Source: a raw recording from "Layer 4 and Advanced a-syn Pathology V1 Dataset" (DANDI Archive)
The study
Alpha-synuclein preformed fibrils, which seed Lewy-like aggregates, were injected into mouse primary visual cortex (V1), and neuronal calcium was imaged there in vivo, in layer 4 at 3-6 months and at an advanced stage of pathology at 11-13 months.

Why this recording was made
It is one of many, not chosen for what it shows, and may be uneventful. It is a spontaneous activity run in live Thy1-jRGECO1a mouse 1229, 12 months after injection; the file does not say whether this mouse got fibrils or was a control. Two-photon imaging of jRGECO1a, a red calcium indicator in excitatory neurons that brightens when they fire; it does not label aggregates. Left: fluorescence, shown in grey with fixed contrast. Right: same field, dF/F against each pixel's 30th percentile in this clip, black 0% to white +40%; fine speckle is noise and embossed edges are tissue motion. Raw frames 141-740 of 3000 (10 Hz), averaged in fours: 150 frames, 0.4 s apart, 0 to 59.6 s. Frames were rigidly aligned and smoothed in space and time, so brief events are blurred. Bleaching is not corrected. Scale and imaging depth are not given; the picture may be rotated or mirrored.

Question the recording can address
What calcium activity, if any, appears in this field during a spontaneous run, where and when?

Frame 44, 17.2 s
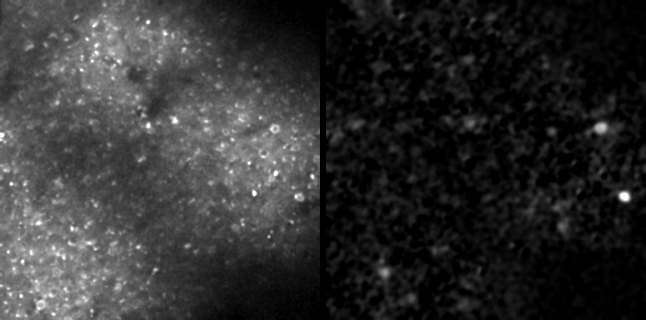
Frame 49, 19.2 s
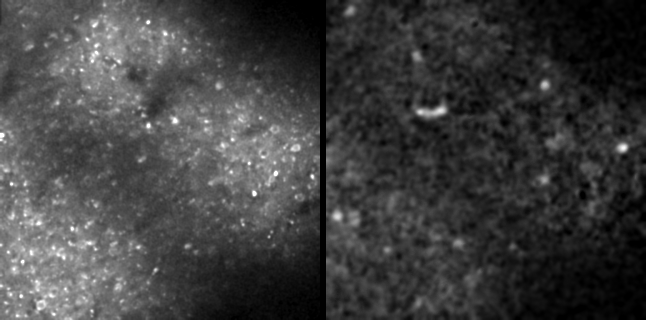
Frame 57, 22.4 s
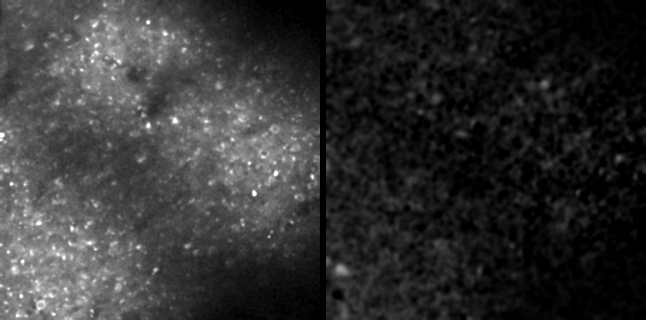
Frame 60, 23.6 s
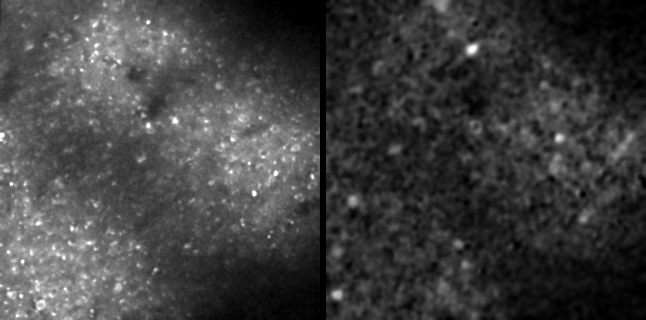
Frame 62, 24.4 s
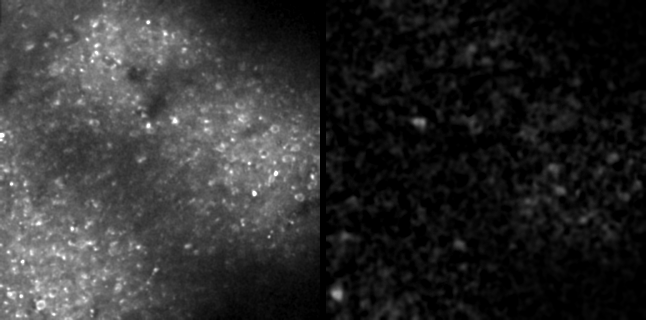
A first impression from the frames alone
A neuron that fires strongly when its neighbours are quiet. Seen: the same ring-shaped soma is bright at 17.2, 20.4, 38.0 and 59.6 s, while the neuropil is low or falling and few other cells are active. It also stands out as a ring in the resting image, so motion is unlikely. The notes give a correlation of about -0.5 with the field-wide level. Known: cortical cells differ in coupling to the local population, and weakly coupled ones are called soloists. A cell that merely ignores the population should not avoid bouts, so a negative relation would be the unusual part. Guess: selective input, intrinsic bursting, inhibition during shared bouts, or preference for another arousal state. There are only about four events, and neuropil contamination could hide activity during bouts.

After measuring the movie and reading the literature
One neuron fires mostly while neighbours are quiet
In one minute of recording from a mouse's visual cortex, one nerve cell brightened clearly six times, five of them while the surrounding tissue was in its dimmest quarter, but it is one cell picked from 144 and the pattern could be chance.

First, what is missing. The claim needs correction for having picked one cell, the full 3000 frames, and pupil and running. The first was run and came out against it on raw traces; the others cannot be run here.

What is seen: a ring-shaped soma near the right edge brightens by 13-43% six times in a minute in unsubtracted fluorescence. Residual motion is about half a pixel or less and unrelated to the field. All six peaks lie below the median field level and five of six in its lowest quarter; with a lower threshold it is nine of ten below median. Only 0-8 of 154 other somata are active at the peaks, against a median of 9. So the first reader's observation holds.

How strong is it? After the slow decline is removed, r is about -0.37; the reader's -0.5 appears with full neuropil subtraction, which over-corrects this soma. Without detrending the raw sign is positive (+0.18). For this cell alone, circular shifts give p<0.01 at every threshold and detrending width tried. Yet two of the four deepest field dips contain no event, and without the 17 and 38 s windows r is -0.13.

Selection matters most. This is the most negative of 144 strongly active cells. Shifting every raw trace gives one as low in 30% of draws. With 0.7 subtraction the figure is 1.8%, but that favours negative values here. Cells in this field are positive as a group, so the null is permissive and I do not call the relation refuted.

Processing: averaging in fours and smoothing widen events and blur onset against dip, so order within about a second is not readable, but they do not create a 43% transient in one soma. The relation is measured in the left panel, so the dF/F baseline of the right panel did not make it. Excerpting one minute of five could well have: the remaining frames may show events in bouts. The dips are even across the field and some structure measures follow them, so slow axial motion is not excluded, though static structure keeps its contrast.

None of five other movies has a raw negative cell among its strongly active ones, 0 of 356 in the four that have any. The cell cannot be followed: the mouse's other runs show other fields.

The record reports no such analysis and no paper was found. The nearest opened paper describes weakly coupled V1 neurons in macaque. Verdict: a soloist with chance timing, about 55%; true lull preference, about 35%. Cause and mechanism are untested, and fibril status is unknown.

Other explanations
1. True negative coupling or preference for another state: about 35%. For: the 'against' list above; quiet-frame r about -0.23. Against: family-wise p 0.30 raw; two empty troughs; a few events. Selective input, bursting, inhibition and arousal cannot be separated: no pupil, running or spikes.
2. Neuropil subtraction creating the relation: explains -0.37 becoming -0.5, not the sign; about 3% alone.
3. Focus change brightening the soma: about 5%. For: dips are even, about -9% in nearly all brightness deciles; structure gain over all pixels, not detrended, goes with the field at r=0.47, and similarity to the mean image at r=-0.36. Against: detrended gain of static structure does not follow (slope -0.04, r -0.07), shift is unrelated, and the 20.4 s event has no dip. Slow axial motion is not excluded.
4. Instrumental or blood-related dimming posing as lulls: about 2% alone. A pure loss of gain is contradicted by; fewer somata are also active at the peaks.

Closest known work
Nearest opened: PMC13171287 (keyword passages), macaque V1 and V4, choristers and soloists, soloists following ON-OFF transitions less. Same: weak coupling in V1. Differs: spikes, attention task; passages read do not describe cells preferring OFF periods. What is left as new is only the possible negative sign in one mouse V1 cell, unproven.
PMC11934222 (opened, keyword passages): rat frontal cortex, a minority of pairs anticorrelated in nonREM sleep. Differs: pairs, spike timing within UP states, faster.
PMC8643497 (opened, keyword passages): striatal fibril seeding, somatosensory cortex, raised spontaneous activity and whisking-associated synchrony. Differs: passages read show no negatively coupled cells.
PMC6450901 (not opened, listing): rat motor cortex, strong body coupling; its title says this implies weak neuron-to-neuron coupling.
PMC6181368 (not opened, listing): the Thy1-jRGECO1a mice.
PMC4449271 and PMC6525101 (recalled as Okun 2015, Stringer 2019) could not be opened and are not used.

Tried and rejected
Undetrended correlation: dominated by the slow decline. First motion script failed on a library argument, replaced in a check. An event at the 8 s trough: fitted-correction values 1.4-1.7%, not an event. A group of negative cells after full subtraction (target rank 4 of 148): (59,143), (272,59), (203,235), (307,65) (row, column) have positive raw correlation, so mostly subtraction. Coupling to the fraction of active somata, not detrended: r -0.21, rank 5 of 148, circ p 0.02, weaker than the field measure. A 10 s rhythm of dips: 0.1 Hz peak, not pursued. Matching the cell in the mouse's other runs failed. Not run because data are absent: deconvolution over 3000 raw frames, pupil, running.

